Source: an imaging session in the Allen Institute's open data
# A motor cortex neuron that fired with movement at rest and faded when it could earn water

A neuron that bursts often at rest looks like a good handle for a brain-computer interface. In this session it was a poor one. An excitatory cell in the upper layers of a mouse's motor cortex was active a third of the time before the task. Once its activity could earn water it grew quieter, until it was active only 3% of the time. About a minute and a half after the task ended, it was bursting at full strength again.

Its neighbours offer a clue. At rest, this patch of cortex switched among a few long-lived patterns, and the chosen cell fired with the mouse's larger spontaneous movements, including those that broke a spell of stillness. The task brought in a different set of cells, and the chosen cell's bursts came in partly different company. The session shows that plentiful resting activity does not guarantee that an animal will call on a neuron.

## The circuit and the experiment

Layer 2/3 of primary motor cortex combines sensory and thalamic input with local recurrent excitation, and passes the result to the deeper layers that command movement. Here 23 of its excitatory neurons, picked by the experimenter, were followed 125 µm below the surface in a head-fixed, five-month-old female mouse. They carried the slow calcium indicator GCaMP6s, which mainly reports bursts of spikes. Signal sizes below are percentages above each cell's baseline fluorescence. A cell counts as active when its signal stands well clear of the imaging noise.

One neuron, the conditioned cell, controlled a motorised water spout. After a sound cue, fluorescence above a threshold stepped the spout towards the mouth, with a delay of about 0.1 s. If the spout covered 6 mm within 10 s, a lick released water. A light flash of about 2.5 s, apparently a masking light for optogenetic experiments, followed every trial, whatever the outcome. The next trial waited until the cell had been quiet for half a second. The task ran for 78 trials over 19 minutes.

The same cells were also followed through 4 minutes of rest beforehand and two 10-minute rests afterwards. The later rests included flashes about every 11 s, and were separated by an 11-minute block with additional light that is not considered here.

In published work with this task, mice typically learn within tens of trials, and the conditioned cell's response roughly doubles by trial 40 while most neighbours change little (Daie and colleagues, 2026, bioRxiv preprint). Everything measured below comes from one session in one mouse, whose earlier training is unknown. Body movement is inferred from sideways shifts of the brain larger than about 1 µm, so its timing is good to about a second and the body part is unknown.

## The conditioned cell faded while task cells kept working

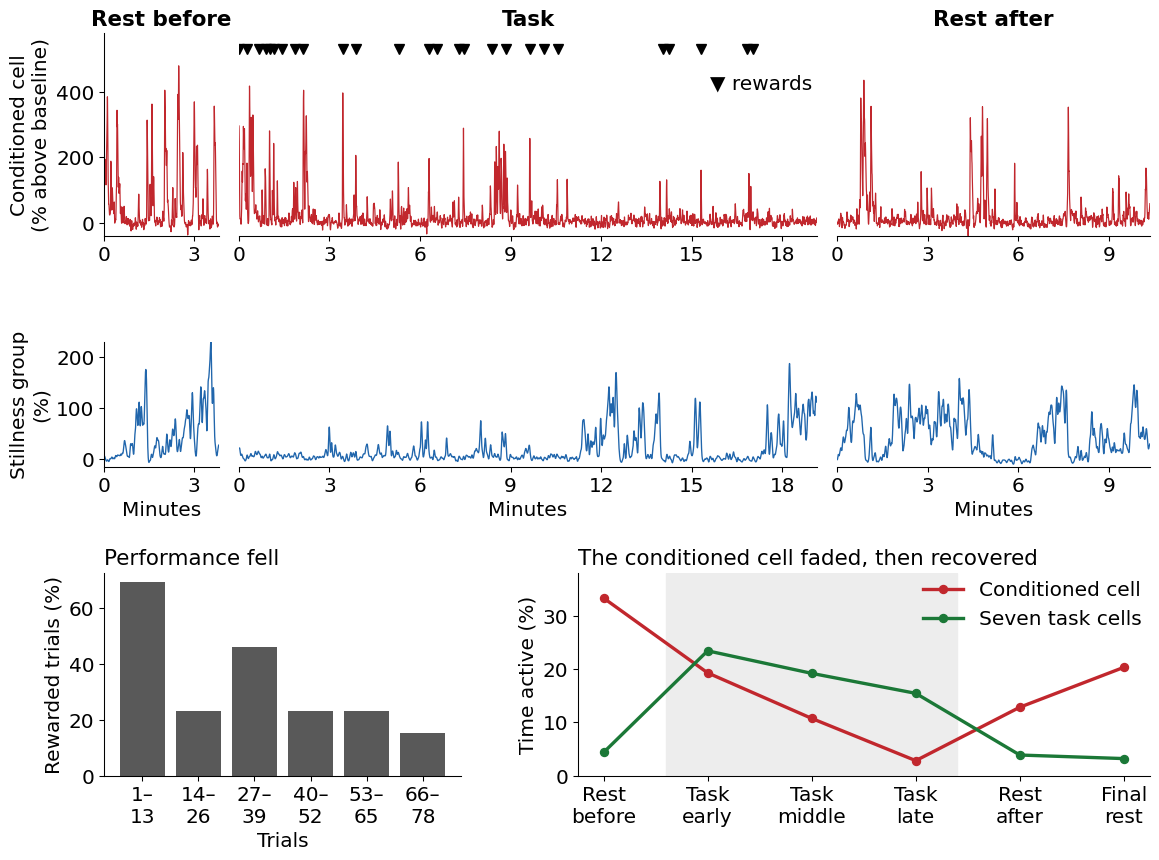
The mouse earned 9 rewards in the first 10 trials and only 17 in the remaining 68. The conditioned cell was active 33% of the time in the preceding rest, then 19%, 11% and 3% in successive thirds of the task. Its bursts numbered 26, 18 and 6. The decline was uneven, with drops after about two and eleven minutes and a flurry in between. About five minutes in, the threshold was lowered and the water valve was held open a third longer. Neither change brought a lasting recovery.

The early successes need no learning to explain them. During those first ten trials the cell was active 36% of the time, about its resting level. In the preceding rest, 78% of all ten-second stretches already contained a burst.

Bleaching or lost focus cannot explain the fading. The cell's baseline dimmed by only about 5% over the task. Its first run of bursts in the following rest reached about 450%, matching its largest in the task, and it was active 13% and 20% of the time in the two later rests, despite the flashes.

Nor had the whole circuit gone quiet. Between the first and last thirds of the task, the median cell kept 73% of its active time. The conditioned cell kept 15%, the steepest loss of all 23, although one closely correlated neighbour fell nearly as far. Seven cells were at least twice as active in the task as in any rest. These task cells were active 3–4% of the time at rest, 23% early in the task and still 15% late in it.

The quick recovery suggests that the conditioned cell lost its input and kept its ability to fire. Its resting behaviour gives a clue to what that input was.

## At rest, two groups of cells took turns

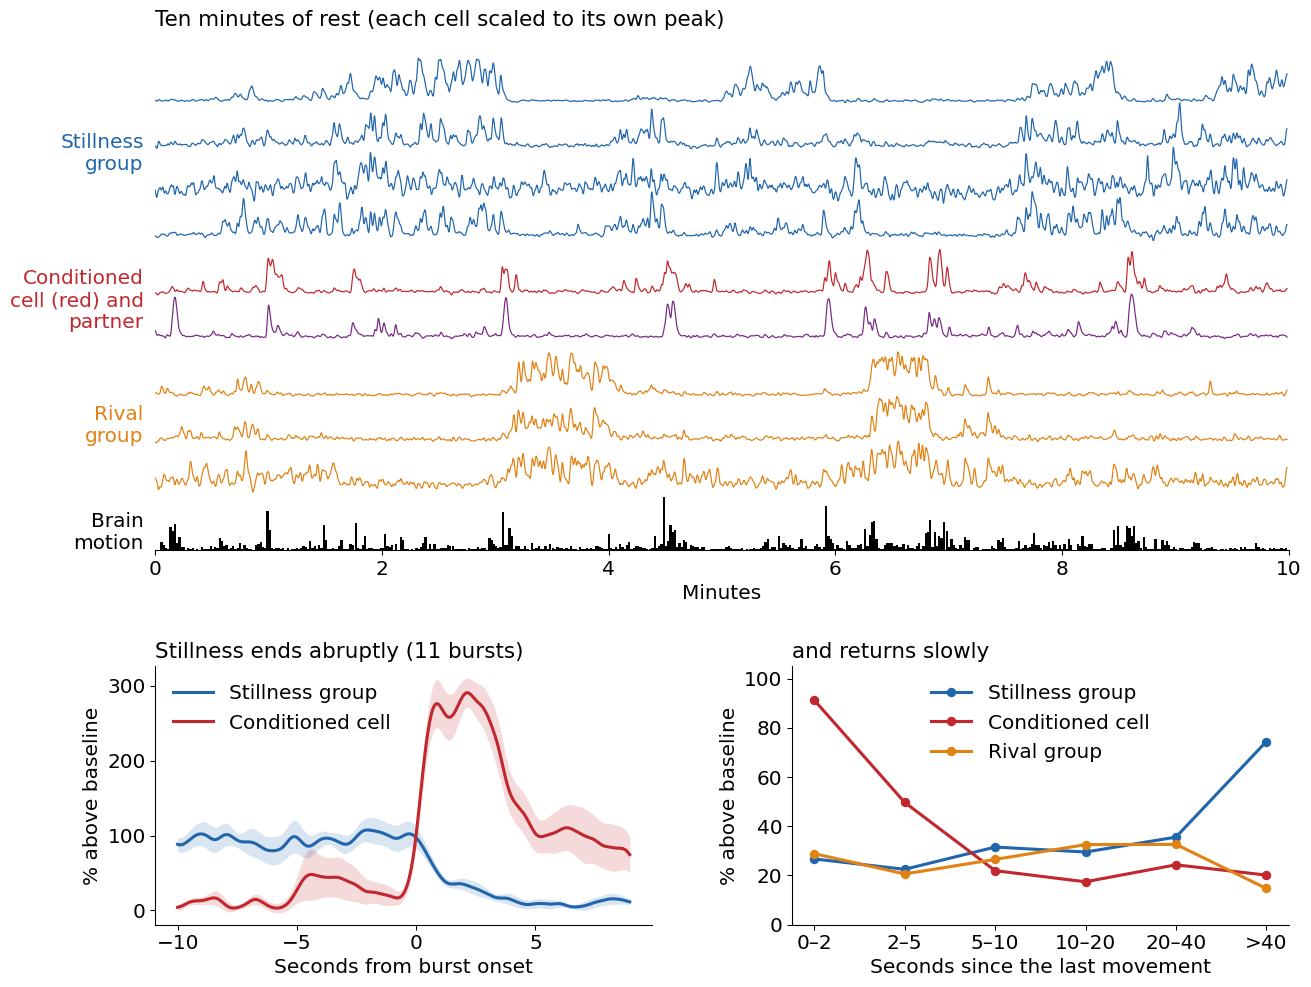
Three small groups stood out in the first rest: four cells that I call the stillness group, three that I call the rival group, and a cluster around the conditioned cell. The first two groups held together in the later rests, which played no part in defining them. Correlations averaged 0.44–0.45 within the stillness group and 0.48–0.82 within the rival group, against 0.04–0.08 for the median pair of cells.

The stillness group built up when the mouse stopped moving. Its signal stayed between 22% and 36% for the first 40 s after a movement and averaged 74% beyond that (p < 0.001 against time-shifted traces), though the rise was weak in the final rest. Its nine long episodes lasted 25–157 s. The rival group had six long episodes of 17–56 s. Some began just after a movement, but on average this group showed no consistent relation to movement, and what it represents is unknown.

The two groups avoided each other. Across the later rests, the stillness group was strongly active for 418 s and the rival group for 122 s, with no overlap at all. Independent groups would have overlapped for about 35 s (p = 0.01). With a looser definition of activity they overlapped for 37 s, against 114 s expected.

Members shared more than a slow rise and fall. Inside the episodes examined, the three rival cells burst together from second to second, with correlations of 0.54–0.78. So did three of the stillness cells, at 0.46–0.76. The fourth followed the same episodes but largely kept its own timing. Correlations with cells outside the group averaged near zero, which argues against a common background glow as the cause. No two cells shared their frame-to-frame noise, though a cell and its own dendrite could pass that test.

A plausible mechanism has two parts. A slow change in arousal or posture selects which group may fire, and shared input or recurrent excitation then binds its members into common bursts. The groups might also suppress each other through interneurons, but opposite responses to one outside signal would look the same.

## The conditioned cell fired with movements, some of which ended stillness

Of all 23 cells, the conditioned cell responded most strongly to movement at rest. It averaged 91% within two seconds of a brain shift and 25% at other times (p < 0.001). One other cell, its resting partner, behaved much the same way. Their large bursts lasted seconds and recurred with a stereotyped rise, which a brief shift of a few micrometres is unlikely to mimic.

The size of the movement mattered, and preceding stillness did not. The cell averaged 150% when a movement shifted the brain by more than 2 µm and 51% for smaller ones. It averaged 71% for 17 movements made while the stillness group was active and 80% for the other 29.

Eleven large bursts of the pair, about half of the total, arrived while the stillness group was active. The group then collapsed. Three to eight seconds later its signal had fallen by a median of 96%, compared with 17% after random moments of similar activity. Twelve mostly small movements that drew no burst lowered it by only 6%. In the ten cases where it returned after a collapse, it took a median of 55 s, ranging from about ten seconds to two minutes. The group therefore switched off far faster than it came back. The lower panels of the figure above show both transitions; shading in all figures is the standard error.

Other work makes such a switch plausible. In whisker motor cortex, about half of layer 2/3 units reduce their firing as movement begins (Sreenivasan and colleagues, 2016, Neuron). In layer 5B of motor cortex, movement quiets some cells while noradrenaline-dependent excitation drives others (Schiemann and colleagues, 2015, Cell Reports). Probably one arousal or motor signal both excited the conditioned cell and shut off the stillness group. Nothing here shows that the cell itself caused the switch.

Head-fixed mice also often fall asleep during imaging (Turner and colleagues, 2020, eLife). My guess is that the stillness group marks drowsiness, which the larger movements interrupt. Without pupil or brain-wave measurements, that remains a guess.

## In the task, the same cell kept partly different company

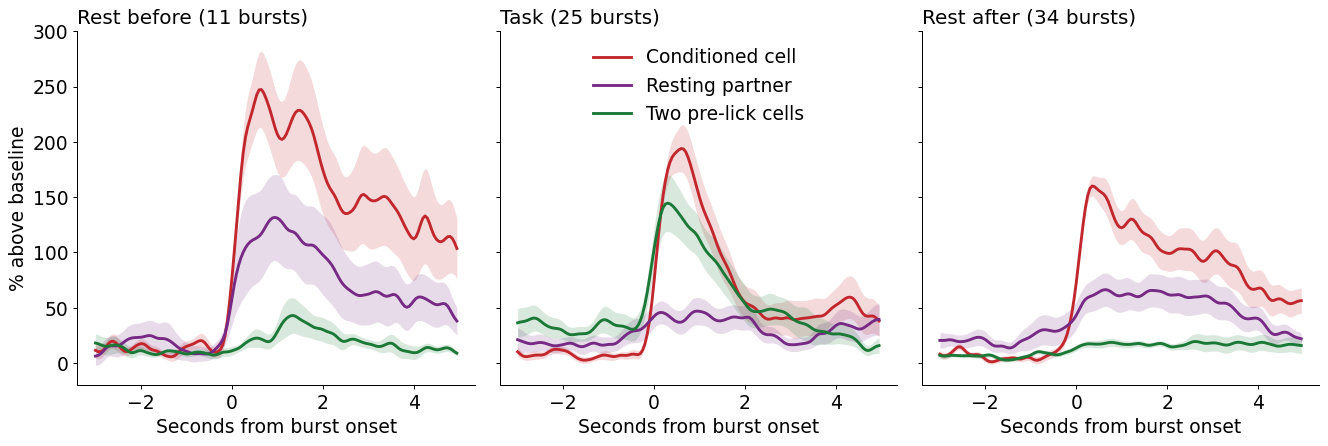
The conditioned cell and its resting partner were correlated at 0.66 before the task, 0.14 during it, and 0.69 and 0.67 in the two rests afterwards. This was the largest loss of correlation among all 253 pairs. It was already complete in the first ten trials, when the conditioned cell was still very active, so the later fading cannot explain it.

The partner had not fallen silent; it was somewhat more active in the task than at rest. At rest, 20 of its 24 large bursts came with a burst of the conditioned cell. In the task only 3 of 22 did. The coupling concerned large events only, since small bursts of the conditioned cell barely involved the partner even at rest.

Two task cells, both of which fired before rewarded licking, joined the conditioned cell's bursts instead. They rose by 86% during its task bursts and by 11% during its resting bursts, although its own initial rise was the same in both settings, about 140%. They still rose by about 55% during nine bursts with no spout movement. These two were singled out after looking at the data, and their overall correlation with the conditioned cell was no higher in the task than at rest. Its closest companion in the task, the neighbour that faded with it, was coupled to it throughout (0.52 in the task, 0.32–0.46 at rest).

Movement became a much weaker driver too. Brain shifts were more common in the task, occurring in 20% of samples against 3–13% at rest. Yet the conditioned cell averaged only 29% during them, compared with 85–95% in the later rests. The mouse was moving, but apparently no longer in the way this cell preferred.

The circuit as a whole was only partly rearranged. The pattern of pairwise correlations in the task resembled that at rest (r about 0.6), and the three rests resembled one another at 0.57–0.74. The immediate, reversible separation of the resting pair points to a change of input more than a change of wiring. The two cells probably share a drive tied to spontaneous movement, while receiving different drives during the task.

## Stillness entered the task after the failure had begun

The stillness group was almost absent for the first 11 minutes of the task, strongly active for just 0.1% of the time. It then occupied 28% of the remaining eight minutes, within its resting range of 27–42%, and it filled the whole last minute. Cues, flashes and spout movements continued throughout. Almost none of the 215 licks in those eight minutes fell inside these episodes. Brain shifts were half as frequent within them as in the rest of the late task, 9% of samples against 20%.

It is tempting to conclude that the mouse dozed off and therefore failed. But success had already dropped to 12 of 36 trials between the second and eleventh minutes, before the group returned. Its return did coincide with a second drop, to 5 of 32 trials, and the conditioned cell's active time fell from 13% to 3%. Even then the cell was equally quiet inside and outside stillness episodes. The group's activity before a cue hardly predicted the outcome: it ranked a miss above a hit 56% of the time, where 50% is chance. The mouse also still drank eagerly, licking a median of 24 times in the three seconds after its last five rewards, against 22 after its early ones.

Disengagement may thus have followed scarce reward and then deepened the failure. Two of the last five rewarded trials contained a burst that came just as a stillness episode ended, as often happened at rest.

## Other cells led the lick, and drinking quieted half the sample

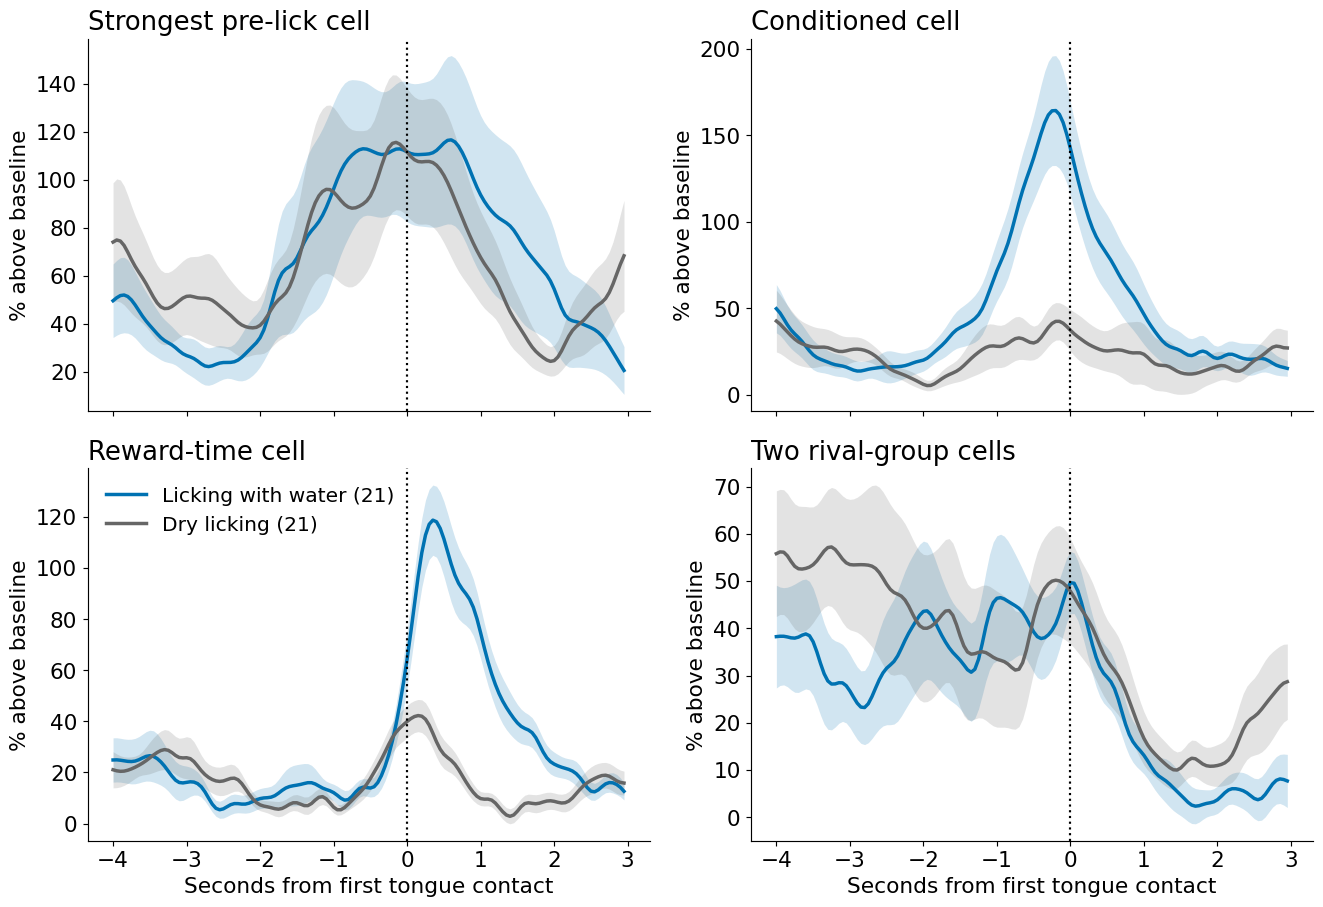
The mouse sometimes licked the nearby spout when no water was due. Comparing 21 such dry bouts with 21 rewarded ones helps to separate cells tied to the act from cells tied to success.

Four cells besides the conditioned one rose in the second before rewarded licking. Two also rose before dry licking, though less strongly (p = 0.01–0.02). The stronger reached half its peak about 1.4 s before tongue contact, rising on average by 75% before rewarded bouts and 45% before dry ones. It was erratic, rising clearly before only 11 rewarded and 7 dry bouts. Spout steps without licking raised it by only 9%. The second reached half its peak about 0.85 s before contact. These cells may take part in preparing or starting the reach of the tongue, although licks that missed the spout would have gone undetected.

The conditioned cell reached half its peak 0.8 s before rewarded contact, as the task all but requires. Before dry licking it rose by an insignificant 9%, compared with about 100% before rewarded licking. Preparing to lick was therefore not enough to recruit it. No recorded cell reliably rose in the second before its bursts, so this small sample contains no obvious upstream trigger.

One task cell came last, peaking 0.4 s after water delivery. It rose by 89% with water and 21% with dry licks. Reward responses are known in motor cortex (Lee and colleagues, 2022, eLife). But this cell began to rise just before the water came, and dry bouts were much less vigorous, typically two licks against eight in the first 0.8 s. It may signal the start of committed licking as much as reward.

During sustained licking, 11 of the 23 cells, including all four stillness cells, were below their usual activity. Two rival cells dropped from 39% to 5%. Drinking may withdraw preparatory drive or recruit local inhibition.

## Much of the spout's movement did not come from the cell

The conditioned cell did decide most outcomes. Water followed in 23 of 30 trials containing a clear burst and in 3 of 48 without one. The step-by-step feedback was much less faithful, because the threshold lay within the noise of this dim cell's signal.

In 36 trials the cell showed no detectable calcium transient. The spout nevertheless made a median of 6 of the 11 steps needed, one of them the step that opened nearly every trial. In these trials 5.8% of image frames exceeded the threshold, close to the 5.4% expected from imaging noise alone, and 82% of those frames stood alone, far too brief for this indicator. Over the whole task, about half of the steps after the opening one occurred without a detectable transient. Noise never earned a reward in those 36 trials, but with the opening step it routinely carried the spout halfway.

Reinforcement depends on feedback that distinguishes useful activity from useless activity. A spout that approaches while the cell is silent could reinforce whatever else the circuit happens to be doing, including waiting. One session cannot show that this caused the failure.

## What the session suggests

The measurements show a cell whose activity and partners depended on context, within a circuit that kept its resting groups across an unsuccessful task. My interpretation is that the cell owed much of its promising resting activity to spontaneous movements, that the task replaced these with waiting and licking, and that noisy feedback gave the circuit too little guidance to find another way of driving it. If so, conditioned cells that fire mainly with spontaneous movement should be harder to train than equally active cells that already take part in the task. That prediction could be tested across the other sessions of this experiment.

